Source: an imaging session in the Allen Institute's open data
# Twenty cells that listen to their neighbourhood in mouse motor cortex

When a few neurons in this patch of motor cortex were made to fire, almost none of the cells around them followed. Most became slightly quieter. The exceptions were nearly always the same 20 cells out of 400, which typically answered to two-thirds of the stimulated sites 50–200 µm away. I call them listeners. They responded late, were active together when the mouse was left alone, and lagged most other cells when it collected a reward. They behave like inhibitory interneurons, although no marker confirms this.

The same session contained a task in which one neuron controlled a water spout. The mouse succeeded on 94% of trials, yet that neuron's resting signal would have done about as well. The circuit's activity mainly built up as the spout and the lick drew near, and the inputs to the listeners came through the task without measurable change.

## The circuit and the experiment

Layer 2/3 of motor cortex consists mostly of excitatory pyramidal cells, mixed with a smaller number of inhibitory interneurons. Paired recordings in other cortical areas show that one pyramidal spike does little to another pyramidal cell but can fire a parvalbumin interneuron. Trains of spikes recruit somatostatin interneurons, whose input synapses strengthen from one spike to the next. Both routes return inhibition to nearby pyramidal cells (Jouhanneau, Kremkow and Poulet, 2018, Nature Communications).

This recording comes from one nine-month-old female mouse, 155 µm deep in primary motor cortex. A driver based on the glutamate transporter VGLUT2 (Slc17a6-Cre) switched on a light-gated channel, ChRmine, along with the calcium indicator XCaMP-G. An injected virus also supplied a cell-body-targeted indicator, GCaMP8s, under the synapsin promoter, which is active in all classes of neuron. Light should therefore fire excitatory cells, while both excitatory and inhibitory cells can be seen.

The field was imaged 58 times a second. It was dim, and 400 cells had clear activity of their own. Distances assume a field 0.9 mm wide, which gives cell bodies of about 14 µm. The scale stored with the recording would double every distance and make the cells implausibly large.

A laser stimulated 100 sites one at a time, for 92 ms each, about 21 times per site. Every site responded, typically with a 320% rise in fluorescence. The light was aimed at one cell but typically activated about four cell-sized profiles within 30 µm, so a site is best thought of as a small cluster. Only cells more than 50 µm away count below as distant.

After this mapping came four minutes of rest, 78 task trials, another rest and a second mapping. In the task, the fluorescence of one conditioned neuron stepped a spout towards the mouth. Thirteen steps within ten seconds earned water. The mouse was experienced, in its 28th logged session. Daie and colleagues (2026, bioRxiv preprint) report that mice in this task typically raise the conditioned neuron's activity within tens of trials, with little change in most other cells.

## What happens when a few cells fire

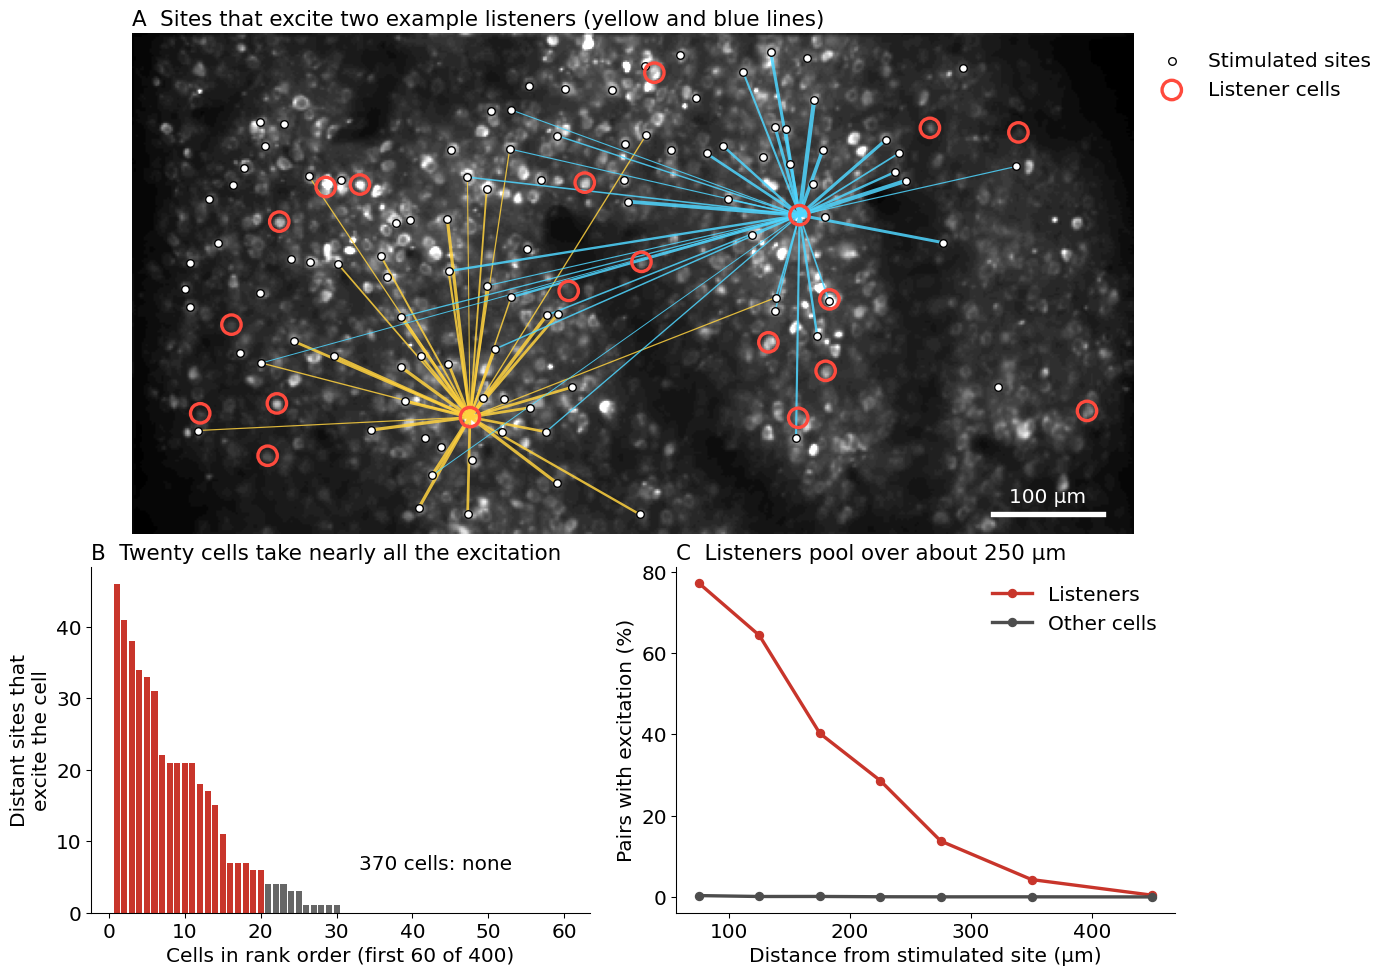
### 1. Five percent of the cells receive 95% of the detectable excitation

Among about 39,000 pairings of a site with a distant cell, 446 showed clear excitation over the two mappings, where chance would give about four. Twenty cells accounted for 423 of them. Each of these listeners was driven by between 6 and 46 sites, whereas 370 cells were driven by none. About 15 more listeners appeared among profiles too faint or quiet to count among the 400.

At 50–150 µm, a site excited a listener in 70% of pairings and any other cell in 0.2%. For listeners the figure fell to 29% at 200–250 µm and 4% at 300–400 µm. The typical response was a 56% rise in fluorescence, large enough to see on about half of single trials. The senders were not special: 95 of the 100 sites drove at least one listener, and the typical site drove four.

Listener identity held up on independent trials. The 19 cells picked out from the first mapping alone received 87% of the excitation found in the second.

The likely mechanism is dense convergence of local excitatory axons onto a small class of easily recruited cells. Because calcium imaging mainly reports spikes, the silence of the rest does not mean that they lack connections. It means that a burst in a few neighbours rarely makes them fire.

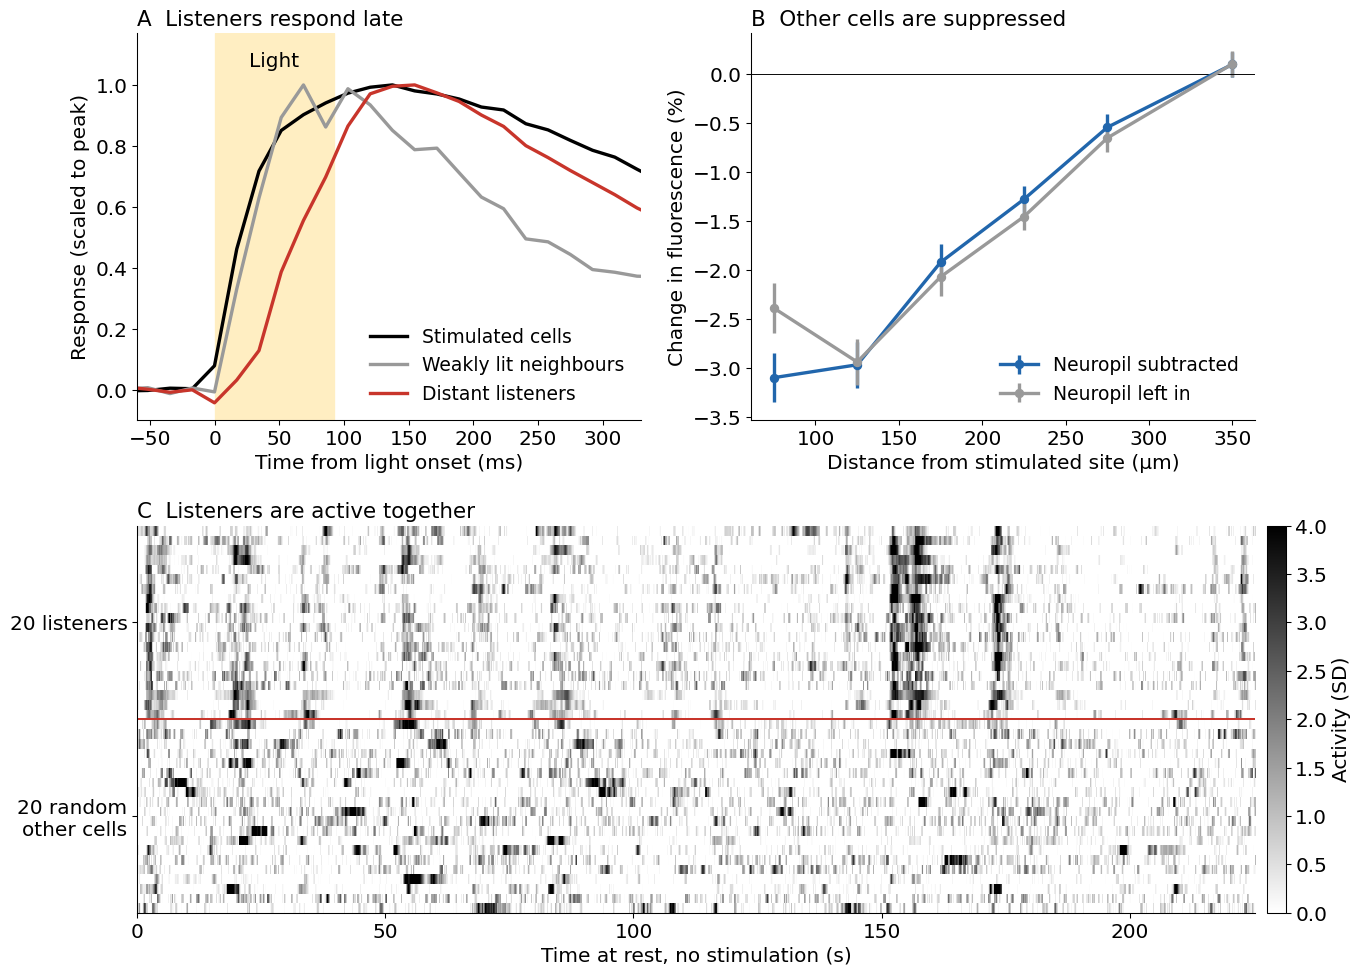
### 2. Listeners respond about 50 ms after the stimulated cells

Stimulated cells reached half their response about 20 ms after the light came on. Listeners took a median of 67 ms, with a range of 43–92 ms across cells. The delay hardly depended on distance or on the size of the response. It would suit synapses that need several spikes to build up, as those onto somatostatin cells do.

Stray light is the obvious rival explanation, and it fits poorly. Ordinary cells at the edge of the beam gave responses as small as the listeners', but rose in 22 ms. One listener happened to be a stimulation target itself. Its fluorescence rose by 153%, less than the 193% produced by its best distant site, and it still took 73 ms, while three neighbours caught in the same light took under 30 ms. An interneuron lacking ChRmine and driven by those neighbours would behave this way, though so would a cell with slow calcium handling.

A listener's response did not track the size of the targeted cell's response, either from trial to trial (correlation 0.02) or across sites. The drive may come from the whole lit cluster, including cells above and below the focal plane. These are therefore measures of influence, and they do not prove single synapses.

### 3. The other cells are suppressed over the same territory

Ordinary cells 50–200 µm from a site dimmed by an average of 2.6% just after stimulation, relative to trials on which the site was far away. The effect was small for any one cell but very consistent, with the same sign around 97 of the 100 sites. It was about 3% within 150 µm, 1.3% at 200–250 µm and 0.5% at 250–300 µm. It was nearly the same, 2.4%, without any correction for the glow of the surrounding neuropil.

Beyond the immediate neighbours, then, the net effect of a burst on ordinary cells is inhibitory. Suppression and listener recruitment fade over similar distances, which suggests a loop in which pyramidal cells drive listeners and listeners inhibit pyramidal cells. The evidence that the listeners themselves do the inhibiting is weak, however. Sites that drove them harder produced only slightly more suppression (rank correlation about 0.2, and not reliably significant). Interneurons outside the plane, or with weak calcium signals, could carry much or all of it.

### 4. Listeners act as a group without any stimulation

Listeners were identified purely by their responses to the laser, yet they also stood apart at rest. The average correlation between two listeners was 0.38, against 0.02 between two ordinary cells. It was still 0.34 for listeners more than 400 µm apart, which share few of the stimulated inputs. The group stayed coherent during the task (0.30) and afterwards (0.32).

Listeners were about 1.8 times as bright as other cells, and many looked like filled discs where other cells looked like rings. Brightness does not explain their coherence, since ordinary cells matched for brightness and signal quality correlated at only 0.08. A correlation of 0.24 also remained after discounting overall population activity, neuropil and a proxy for brain motion.

Pooling from many neighbours would make nearby listeners similar. Their coherence over long distances points to an additional shared input, perhaps related to arousal or movement, neither of which was measured here. Somatostatin cells in motor cortex also show synchronized, action-locked activity, most consistently in the deeper layers (Lee and colleagues, 2026, Nature Communications).

My guess is that the listeners are somatostatin interneurons made visible by the viral indicator. Their rarity, dense input, late response and synchrony all fit. Another interneuron type or an unusual excitatory type remains possible.

## What happens in the task

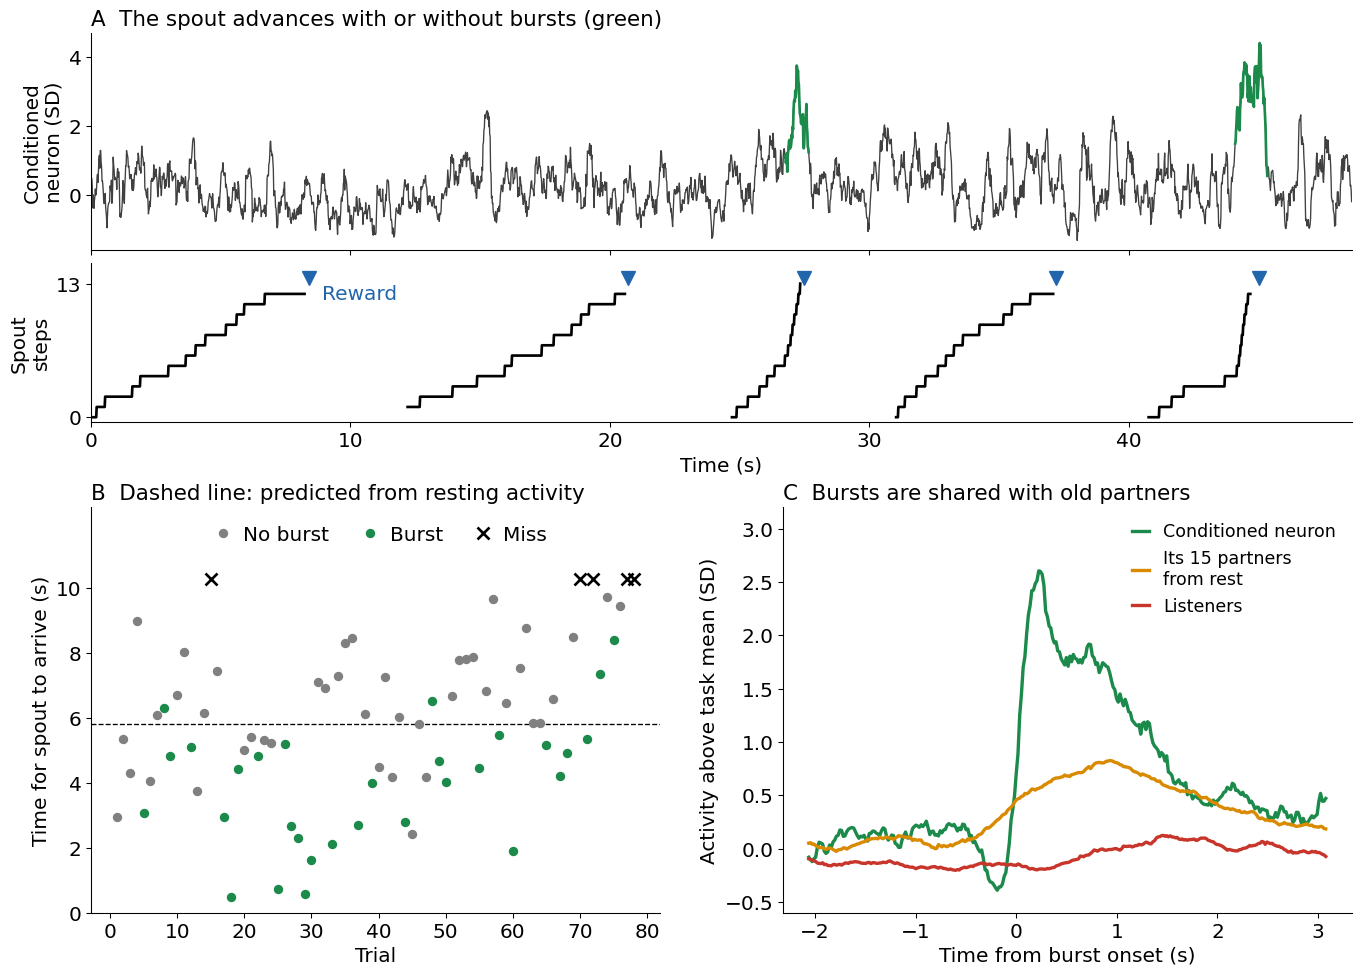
### 5. The conditioned neuron speeds up a reward that was coming anyway

The conditioned neuron produced bursts, meaning calcium events well clear of the noise, that typically lasted around a second and filled 6–8% of the task. During a burst the spout took about 10 steps a second, following the fluorescence within roughly 0.2 s. Between bursts it still crept forward at 1.9 steps a second. Even when the neuron's signal was below its median, the spout took 1.4 steps a second, just enough to arrive in time.

Bursts supplied only 17% of the steps. Of the 73 rewarded trials, 43 contained no burst, or roughly 25 to 50 with looser or stricter definitions. Bursts did shorten the wait, from a median of 6.6 s to 4.3 s. The creep probably came from photon noise and small unresolved events crossing a low threshold, which in the published task is just the median resting fluorescence. In this dim field, frame-to-frame noise made up over 90% of the variance in the neuron's resting signal.

Given the relation between fluorescence and spout speed in the first 45 trials, the neuron's activity at rest before the task would have earned water on at least 98% of trials, in a median of 5.3–5.8 s. The actual median over those trials was 5.0 s. The neuron burst 3.7 times a minute before the task, 3.2 times during it and 4.5 times afterwards. The typical ordinary cell, by contrast, went from 1.6 events a minute at rest to 2.7 in the task.

There are some signs of learning, and the experimenter's note judged it to be very good. In trials 16–30 the burst rate rose from 2.1 to 5.5 a minute, though on only about a dozen bursts, and the wait fell from 5.4 to 4.4 s. The neuron's gain in mean activity from the first 15 trials to the next 30 exceeded that of 96% of cells. But the burst rate was back to 2.2 a minute in trials 31–45.

Later trials are hard to compare. Around trial 45 the same fluorescence began to move the spout less, perhaps because a threshold was reset. Four of the five misses followed a sudden drop in the baseline signal that also affected dark parts of the image. Overall, this neuron shows a passing increase and little evidence of lasting control, possibly because the task demanded so little.

### 6. Its bursts belong to an ensemble that existed before the task

When the conditioned neuron burst during the task, some 80–100 other cells, a fifth to a quarter of the population, were more active than usual. Chance would give about two. Some of this reflects shared timing near reward, but the grouping was already present at rest. Of the neuron's 15 most closely correlated partners before the task, 14 joined its bursts during the task. They were scattered, at a median distance of 255 µm.

The neuron does not appear to drive these partners. Stimulating it detectably excited none of them, and the only distant cells that it did excite were three listeners. No distant site detectably excited it in return. A common input, from other layers or other areas, is the more probable source of the shared bursts, and it may accompany a particular body movement.

Whether listeners joined these natural bursts depended on what the mouse was doing. During the task, none was significantly recruited. In the two rest periods, 18 of the 20 rose with the bursts, 8 of them significantly. Their summed activity also followed that of the ordinary cells more closely at rest (correlation 0.5–0.6) than in the task (0.3). Listeners may thus pool local activity at rest, while other inputs, such as those tied to drinking, dominate them in the task.

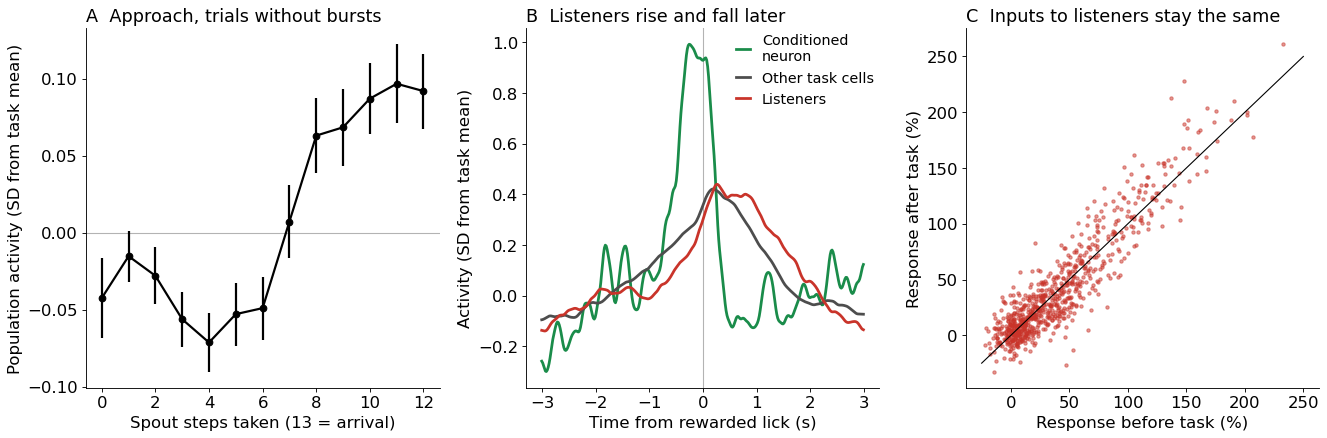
### 7. Activity builds as the spout approaches, and listeners lag

The start cue excited only 9 of the 400 cells. The last second before the rewarded lick excited 89 and suppressed 2, where chance would give about one. The first 1.5 s of drinking excited 116 and suppressed 17. Single trials were much sparser than these totals suggest, as a typical pre-lick cell was clearly active on only about one trial in five. The pre-lick rise was about twelve times larger in these cell bodies than in the neuropil around them.

The creeping spout provides a natural experiment, because it arrived at variable times with little help from the neuron. On the 48 trials without a burst, population activity stayed low for the first six steps and then climbed. It was higher with the spout near than far on 36 of those trials, even leaving out the half second before the tongue first touched it. Spout position predicted activity (standardized weight 0.45, 95% interval 0.21–0.66), whereas elapsed time added no positive contribution. However, allowing for how soon the mouse would lick halved that weight and left it indistinguishable from zero.

The circuit could therefore be sensing the spout through the whiskers, preparing to lick, or driving movements that were not measured here. The conditioned neuron may be caught up in the same response. Its bursts began about twice as often in the second half of the approach as in the first, though this rests on 28 bursts and is borderline (p = 0.05).

Cells peaked in a repeatable order, mostly between 0.35 s before and 1 s after the rewarded lick. The order agreed between alternate trials with a rank correlation of 0.57. The conditioned neuron peaked 0.24 s before the lick, which is partly built in, since its bursts end trials. Ordinary task cells peaked a median of 0.26 s after the lick, and responsive listeners 0.58 s after it. The groups overlapped. Their averages crested almost together, and about a fifth of ordinary task cells peaked later than the typical listener, but listeners both rose and fell about 0.4 s later.

Only 2 of the 20 listeners were significantly active before the lick, but 15 were active during drinking, compared with 27% of other cells. If they are inhibitory, they are well timed to help shut down the activity that built up during the approach. That role is a guess, since they could simply follow licking, and slow calcium signals could contribute to their lag.

### 8. The task leaves the inputs to listeners unchanged

Across 778 pairings of a site with a listener 50–250 µm away, responses before and after the task correlated at 0.93. They averaged 39% before and 40% after. Halves of the two mappings agreed across the task (0.88) about as well as halves of a single mapping did (0.88–0.90). Pairs that were more active together during the task gained no more strength than others (correlation −0.01). The conditioned neuron responded to direct light much as before, at 380% and then 366%, and it drove the same listeners.

Raw responses did grow, by about 30% in stimulated cells and 35–40% in listeners, which could be mistaken for potentiation. Baseline brightness grew by 20–30% in these and other cells alike, so slow optical or indicator drift is the more likely cause, though it could hide a small uniform change.

Daie and colleagues found that connectivity changed with learning when they stimulated groups of ten cells on successive days. The stability here does not contradict that. This task lasted 13 minutes and demanded little, and weak links between ordinary cells were mostly below detection.

## What to take from this session

In this one mouse, the strongest local effect of a few firing cells was to recruit a small, stable, synchronized set of neighbours, while the rest of the surrounding population dimmed. The conditioned neuron's closest natural partners were different cells, which it could not detectably drive. Being active together was thus a poor guide to which cells it could make fire. Whether the listeners are somatostatin cells, and whether they cause the suppression, would take a molecular marker and selective stimulation to settle.

